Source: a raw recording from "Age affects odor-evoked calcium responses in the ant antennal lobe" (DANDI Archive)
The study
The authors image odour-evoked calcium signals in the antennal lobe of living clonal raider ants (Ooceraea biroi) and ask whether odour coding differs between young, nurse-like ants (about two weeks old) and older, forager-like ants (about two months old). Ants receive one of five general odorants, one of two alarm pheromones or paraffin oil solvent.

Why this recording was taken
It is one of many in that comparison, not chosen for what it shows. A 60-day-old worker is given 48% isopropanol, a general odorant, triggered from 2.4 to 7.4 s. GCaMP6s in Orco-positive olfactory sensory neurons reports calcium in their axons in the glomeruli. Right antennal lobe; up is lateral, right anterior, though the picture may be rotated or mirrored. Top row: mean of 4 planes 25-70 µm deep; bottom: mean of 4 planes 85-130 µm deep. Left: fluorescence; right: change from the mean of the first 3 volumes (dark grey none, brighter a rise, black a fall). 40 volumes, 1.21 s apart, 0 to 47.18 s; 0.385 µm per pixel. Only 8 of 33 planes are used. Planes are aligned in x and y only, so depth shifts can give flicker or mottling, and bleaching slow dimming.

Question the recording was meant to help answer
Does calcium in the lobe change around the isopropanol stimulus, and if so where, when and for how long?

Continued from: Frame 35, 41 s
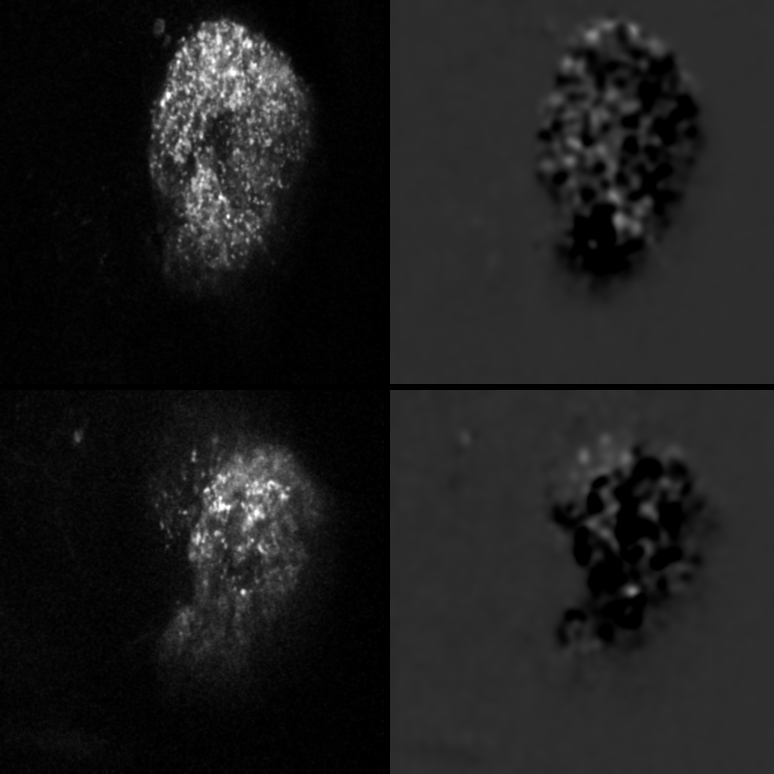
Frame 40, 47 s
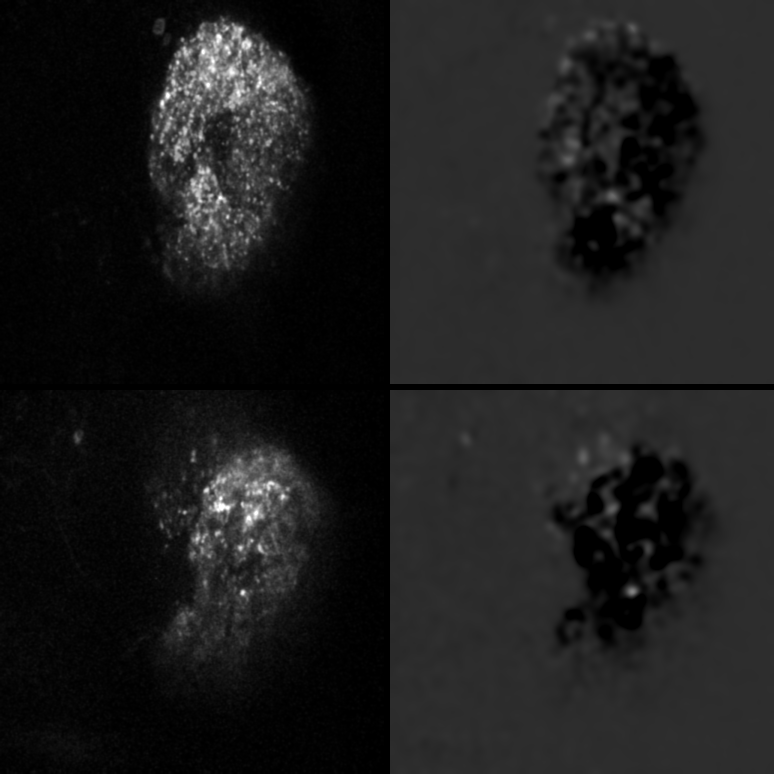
The lobe shifts once more as the recording ends, about 40 s after the isopropanol trigger ended, and its sensory axons show no late odour response. After four nearly unchanged volumes, many shallow rises, including the one beside the medial fall, dimmed together at 46 s and stayed low at 47 s, while the dim pocket sharpened as at 34 s. The medial fall narrowed slightly at first, but it and the nominally anterior falls persist, so a partial return in depth on top of bleaching probably explains this better than calcium clearing. Deep lateral rises dipped and partly recovered, while most deep terminals remain below baseline. The tiny deep medial spot dimmed with the shift but is still bright.

The best evidence for isopropanol input remains the brief early rise in the oval shallow glomerulus, and less surely in the posterior-flank patch, from about 6 to 16 s. Neither is proven in this one trial, because movement began during the stimulus and some edges of the lobe changed as much. Averaging four planes could also dilute other small responses. Whether the odour provoked the movement is unknown from this trial.

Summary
Each olfactory sensory neuron typically uses one receptor with Orco and sends its axon to one glomerulus, so GCaMP6s here reports calcium in the lobe's sensory input. At rest (0-1 s), shallow axons formed a punctate sheet around a dim pocket, and deeper terminals outlined glomerular rims. Shallow axons stayed near resting flicker for the first two volumes after the trigger. At 6 s both depths changed within one volume, suggesting that the brain moved. From 6-7 s an oval shallow glomerulus and a patch on the posterior flank brightened by about 15%, peaked at 8-10 s, and were back near rest by about 17-20 s. Around them a mosaic of neighbouring rises and falls built up among shallow axons after 8 s and deep terminals from 11 s. The shallow mosaic weakened at 16 s, recovered at 17 s and largely held to 33 s, nearly collapsed at 34 s, returned at 35 s, and partly weakened near 39 s and at 46-47 s. Meanwhile the deep layer lost about a quarter of its fluorescence, mostly after 24 s, and the shallow layer about 15%, probably through bleaching plus slow depth drift. The muscles or fluid pressure that might move the brain are not visible.

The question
The movie gives a tentative yes, in a small part of the shallow lobe. The best candidate is an oval glomerulus, about 14 by 6 µm, between the dim pocket and the lateral tip. It rose about 8% at 6 s, peaked near 16% at about 10 s, was still 7% up at 16 s, and was at rest by about 18-23 s. It kept its outline at 7 and 16 s, when the lobe was near its resting level, and was dim at 34 s at a similar level; movement alone does not readily explain that. The posterior-flank patch followed a similar course but lies at an edge. Both places also brightened in another isopropanol recording from this ant, but not in its recording with the alarm pheromone 4-methyl-3-heptanol. Certainty is limited: the repeat trial also moved near 5-6 s, some lobe edges changed as much in this trial, and no solvent trial was compared. The deep layer gives no response that can be separated from movement, and small responses there could be missed in four-plane means.

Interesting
1. The lobe first jumped about 3.6 s after the trigger, then made excursions near 16, 34, 39 and 46 s. The ant may have reacted to the odour, or head muscles or gut pumping may move the brain spontaneously. Movement is likely; its cause is unknown. Filming the antennae and mouthparts during solvent and odour trials, with a calcium-independent marker, would test this.

2. The shallow dim pocket persists throughout, although its border varies. It could contain Orco-negative axons, a tract or few terminals. I am confident that it is a real structure but unsure what it is. Orco and synapsin staining in the same lobe, or electron microscopy, would distinguish these.

3. A tiny focal spot in the deep medial half becomes bright at 24 s and remains so to the end, growing brighter while its surroundings dim. It dips near 33-34 s and at 46 s, when the lobe moves. It could be a spontaneously active terminal, but a bright varicosity drifting into the sampled planes is likelier; confidence in activity is low. The 25 unused planes could be searched for it, followed by faster volumetric imaging without odour.

